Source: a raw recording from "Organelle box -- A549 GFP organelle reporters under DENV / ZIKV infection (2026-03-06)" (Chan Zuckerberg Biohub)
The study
Live A549 human lung adenocarcinoma cells, each well carrying one GFP-tagged organelle marker, were imaged in 3D every 6 h on a spinning-disk confocal, with Dengue virus, with Zika virus or uninfected (two control wells). For this marker there are 9 Dengue fields (well C3), 9 Zika fields (D3) and 17 uninfected fields (A3, B3).

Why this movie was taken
It is one field of the Dengue well in a systematic collection, not chosen for what it shows. Left: GFP-tagged VPS35, a marker for retromer / endosomes, as a maximum projection that may not span the cells' whole depth; gamma 0.7, fixed contrast, and the brightest parts can saturate. Right: label-free phase of the same field, one plane, reconstructed from brightfield. There are 4 frames, at 0, 6, 12 and 18 h after the first; filming began an unspecified few hours after virus was added, and the dose is not given. Scale 0.353 µm per pixel, so each panel is about 210 µm wide. No channel reports which cells are infected. Cells can move, divide or detach unseen between frames, and bleaching, drift and focus are uncorrected. Fields of one well may overlap and are not independent replicates.

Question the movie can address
Do the VPS35 signal and the cells' number, shape and arrangement change over 18 h in a Dengue-exposed well, and does any change differ from the uninfected and Zika wells?

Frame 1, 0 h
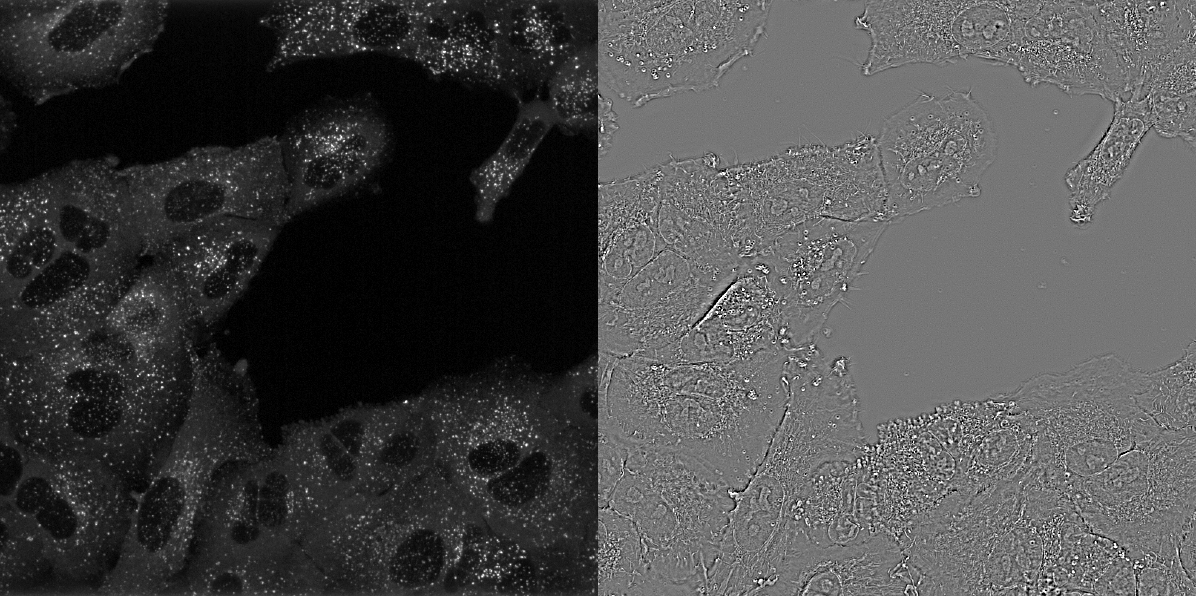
A549 cells are lung epithelial cells that grow as flat, adherent sheets, and here the GFP tag follows VPS35, the core subunit of retromer. Retromer cycles between the cytosol and endosomes. On endosomes, Rab7 and sorting nexins help recruit it (PMC5105194), and it pulls receptors and transporters out of the path to the lysosome, returning them to the Golgi or plasma membrane. Both pools show: bright puncta mark VPS35 on endosomes, and the dim haze that fills cytoplasm but spares nuclei is probably unbound complex.

In other cells, Dengue enters by endocytosis and fuses mostly from Rab7-positive late endosomes, within about 17 min of attaching (PMC2592694), before replicating on remodelled ER. The first round of entry is therefore probably over. The experiment asks whether the endosomal sorting system or the cells' survival and arrangement change as infection may proceed, and nothing here identifies an infected cell.

At this first time point the cells look well attached, spread in islands around open substrate that fills about 28% of the field. Most free edges are thin, but one stretch of the lower island's edge is scalloped and granular, so its cells may be blebbing. Most cells scatter their endosomes through the cytoplasm. The cell protruding from the left island gathers many beside its nucleus, probably around the microtubule-organizing centre, while the slender cell reaching into the gap concentrates them toward its free end, on one side of its nucleus. Such variation between cells is the baseline, not evidence of infection.

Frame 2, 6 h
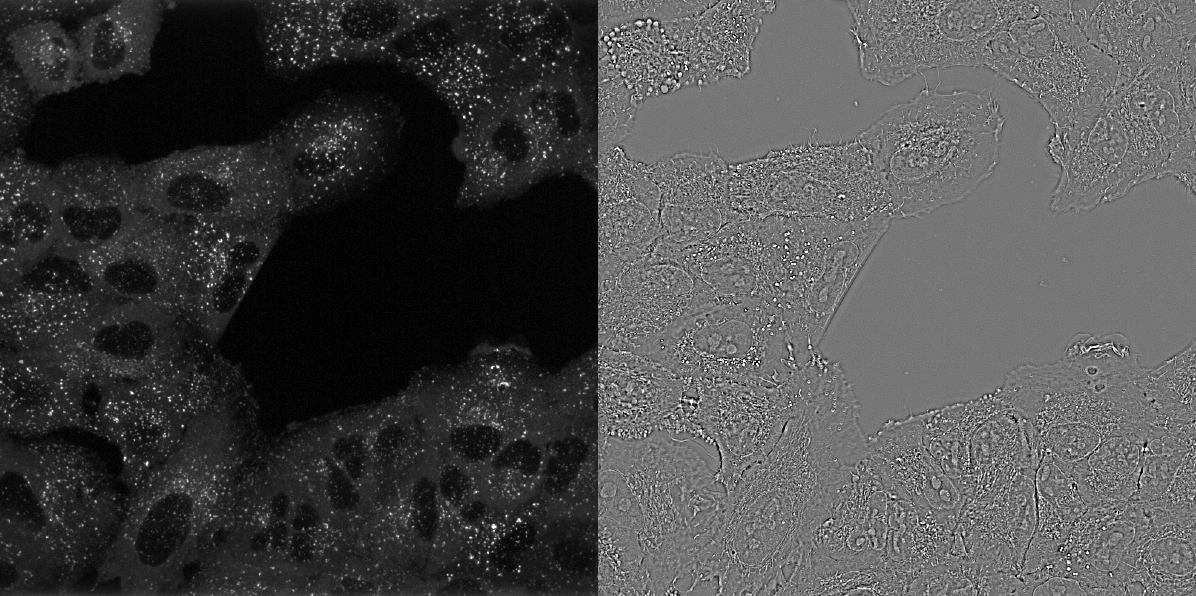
The islands advance, cutting the open substrate from about 28% to 24% of the field, and at the lower island's free edge a cell has raised folded membrane ruffles. Just behind them VPS35 outlines two round, dark-centred vacuoles about 3 µm across, both also visible in phase. These are probably macropinosomes, gulps of medium closed off by actin-driven ruffles. In other cells new macropinosomes recruit retromer (PMC2576169), which lies on tubules that carry membrane proteins away (PMC8325962). Growth factors can drive this in uninfected cells, so it is not a sign of Dengue.

Across the gap from the left island, where a single broad cell with one nucleus lay, two smaller cells now sit side by side, each with its own nucleus and a brighter VPS35 haze. One is contracted and ringed with round blebs. They are probably daughters of a division between frames, still respreading, though cells could have crawled in.

The slender cell is no longer recognizable. A broad lobe of the upper island occupies its place, so it probably spread or merged into its neighbours, though detachment is possible. The protruding cell extends a wider lamella but keeps its endosomes clustered beside the nucleus. More nuclei crowd the lower island, through division, migration or both, and the island's granular edge is now mostly smooth. Elsewhere VPS35 remains punctate over a cytosolic haze, with no widespread rounding or cell loss.

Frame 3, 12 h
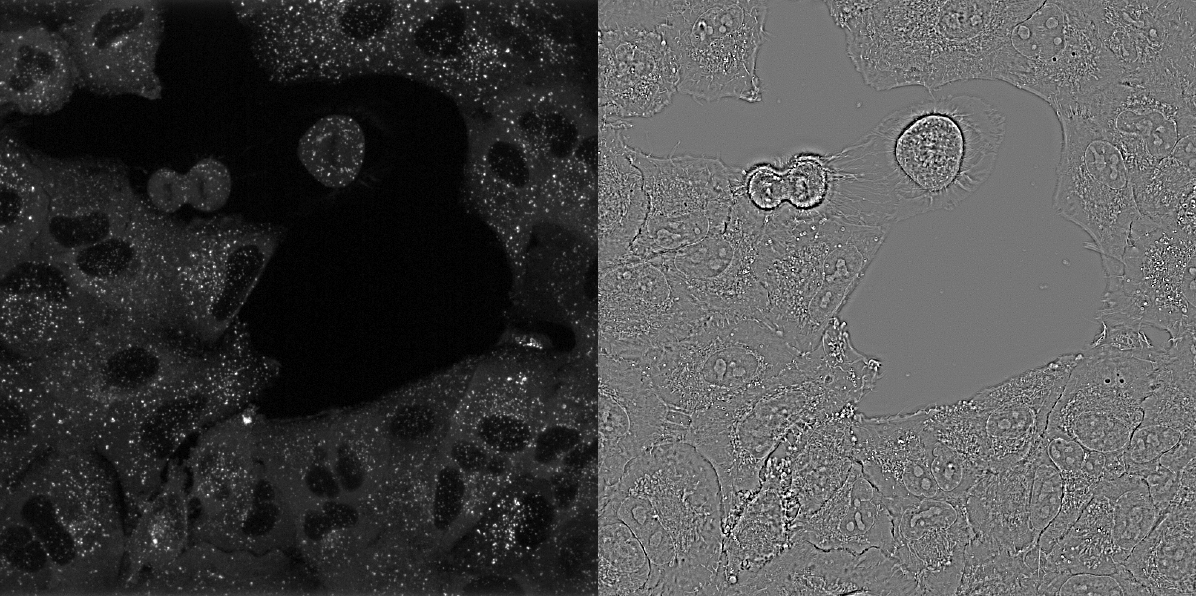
Two edge cells of the left island are dividing, so at least some cells in this Dengue-exposed well still carry out mitosis. The former protruding cell has probably rounded in place. Its faint central bar, excluding VPS35, is likely a metaphase chromosome plate seen edge-on, and retraction fibres still tether it to its old footprint. Its neighbour is further along, with two lobes joined across a cleavage furrow and one dark bar in each, so its chromosomes have probably separated. Endosomes once gathered beside the nucleus are now scattered as puncta through the rounded cell, probably because mitosis reorganizes microtubules, which would let both daughters inherit some.

Meanwhile the upper and lower islands have nearly joined on the right, probably by spreading and crawling, leaving a slit, and open substrate is down to about 18%. VPS35 marks small ring-like structures in a ruffled fold there, suggesting macropinocytosis continues. The large vacuoles are gone. Farther behind the fold, two phase-dark bodies about 1.5 µm wide sit against bright VPS35 puncta. They could be shrunken remains, since macropinosomes shrink as they mature in macrophages (PMC9203271), but six hours is long enough for them to be newer.

The blebbed cell of the earlier pair has smoothed and spread. Where the left and lower islands meet, another cell is now contracted and ringed with blebs, with gaps along its sides, while granular material and one intense VPS35 clump mark the border at the gap. This could be respreading after division, retraction or damage, and none of it is specific to Dengue.

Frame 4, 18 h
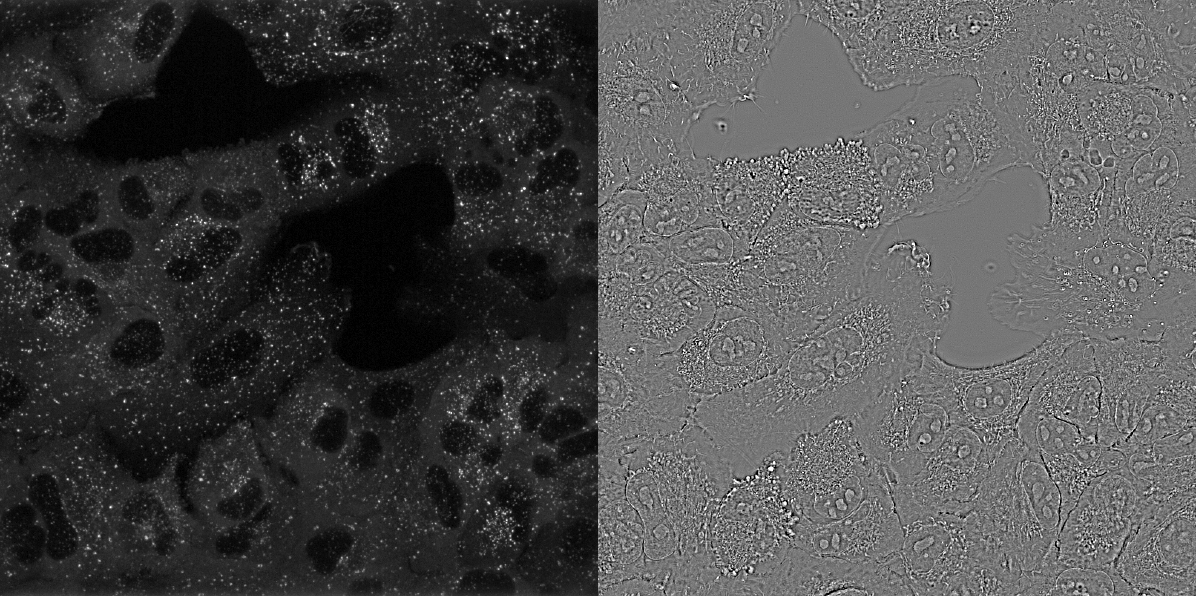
The rounded cells have left mitosis and the sheet has closed fastest in this interval, with open substrate falling from about 18% to 8% of the field. Where the metaphase cell stood, flat cells now bridge the upper and left islands, splitting the gap in two. They are probably its daughters: one nucleus is oval and the other lobed, which would explain the extra nuclear profiles. VPS35 endosomes cluster tightly beside these nuclei again, as bright and dense as in the protruding cell before mitosis, as expected if interphase microtubules re-formed and dynein gathered them.

Where the cleaving pair lay, cells have scalloped, granular edges, a stronger VPS35 haze than the bridging cells and far fewer bright puncta. The cell there before division already had the stronger haze and fewer bright puncta, so much of this contrast was probably inherited. They are most likely daughters still blebbing or respreading, though stress remains possible.

A left-island cell pushes a ruffled lobe into the gap while a very flat cell with faint VPS35 fans out to meet it from the opposite side, and the right-hand slit has closed. The intense clump is gone, but a bleb-edged cell persists at the former border, so local damage remains possible.

Over 18 h cells keep dividing and migrating, with no widespread loss or obvious field-wide VPS35 redistribution. Without infection status, this field alone cannot reveal or exclude a Dengue effect.

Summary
Retromer, reported here by VPS35, cycles between cytosol and endosomes, where it rescues receptors and transporters from degradation. Throughout, these A549 cells keep both pools: endosomal puncta over a haze, probably unbound complex, that spares nuclei. At 0 h they form flat islands around open substrate. By 6 h the islands have advanced. A ruffling cell on the lower edge holds two VPS35-outlined vacuoles, probably macropinosomes, and two small cells, one ringed with blebs, replace a single broad cell, probably by division. At 12 h one left-island cell is rounded, probably in metaphase, with scattered endosomes, and its neighbour is cleaving. The upper and lower islands have nearly met on the right. By 18 h flat cells, probably including daughters of the rounded cell, bridge the gap, with endosomes clustered beside their nuclei. Cells where the cleaving pair stood have scalloped, granular edges. Division, spreading and crawling together probably close the sheet. Adhesion, motility and mitosis persist in at least some cells, while endosomes are rearranged mainly within individual cells.

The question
The movie answers this partly. Arrangement changes clearly: open substrate falls from about 28% to 8% of the field and nuclei become more numerous, although migration and division cannot be separated and lobed nuclei prevent an exact count. Shape changes are local: ruffling and blebbing at 6 h, mitotic rounding at 12 h, respreading and granular edges at 18 h. VPS35 remains mostly punctate. Puncta per cell area fall by 10 to 20% and the median haze by 12%, but bleaching, focus and cell thickness are uncontrolled. A second Dengue field shows little change in puncta and an 11% rise in haze. Comparison fields do not set this one apart in arrangement. Open substrate also shrinks in two uninfected fields (26 to 9%, 15 to 5%), two Zika fields (17 to 2%, 6 to 1%) and the second Dengue field (9 to 0%). Puncta density stays nearly level or rises somewhat in the uninfected and Zika fields. Dividing or blebbing cells also appear in uninfected and Zika fields. The second Dengue field has clusters of rounded, granular, possibly dying cells at 18 h; this field does not. With two fields or fewer per well, and infection status unknown, no consistent Dengue effect is shown, and none is excluded.

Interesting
1. VPS35 outlines 3 µm vacuoles behind ruffles at 6 h, and at 12 h marks small rings in a ruffled fold and puncta against two dense bodies about 1.5 µm wide. Retromer may be retrieving membrane proteins from macropinosomes as they mature and shrink, as it lies on their recycling tubules elsewhere (PMC8325962). Confidence is moderate for macropinocytosis, low for the two pairs being the same. Test with fluorescent dextran uptake, an inhibitor such as EIPA, and minute-scale imaging in infected and uninfected cells.

2. Endosomes beside the protruding cell's nucleus (0 and 6 h) are scattered in the rounded cell at 12 h and clustered in the probable daughters at 18 h. Mitotic loss and recovery of dynein-driven gathering could explain this, sharing endosomes between daughters. The two neighbouring lineages keep their own balance of haze and bright puncta from before division to after it, suggesting inheritance. Confidence is moderate, because lineage is inferred from position and brightness. Test with tubulin and DNA labels, faster imaging and dynein inhibition.

3. Blebbed or granular cells come and go: along the lower island at 0 h, in one of two probable daughters at 6 h (smooth by 12 h), and where the pair had cleaved at 18 h. In a Zika field a rounded cell is followed by two blebbed cells that stay blebbed for 12 h, and uninfected cells bleb too. Slow respreading after mitosis is the likeliest cause, with stress possible. Confidence is moderate that this is not Dengue-specific, low on cause. Test with lineage tracking, death reporters and viral-antigen staining.

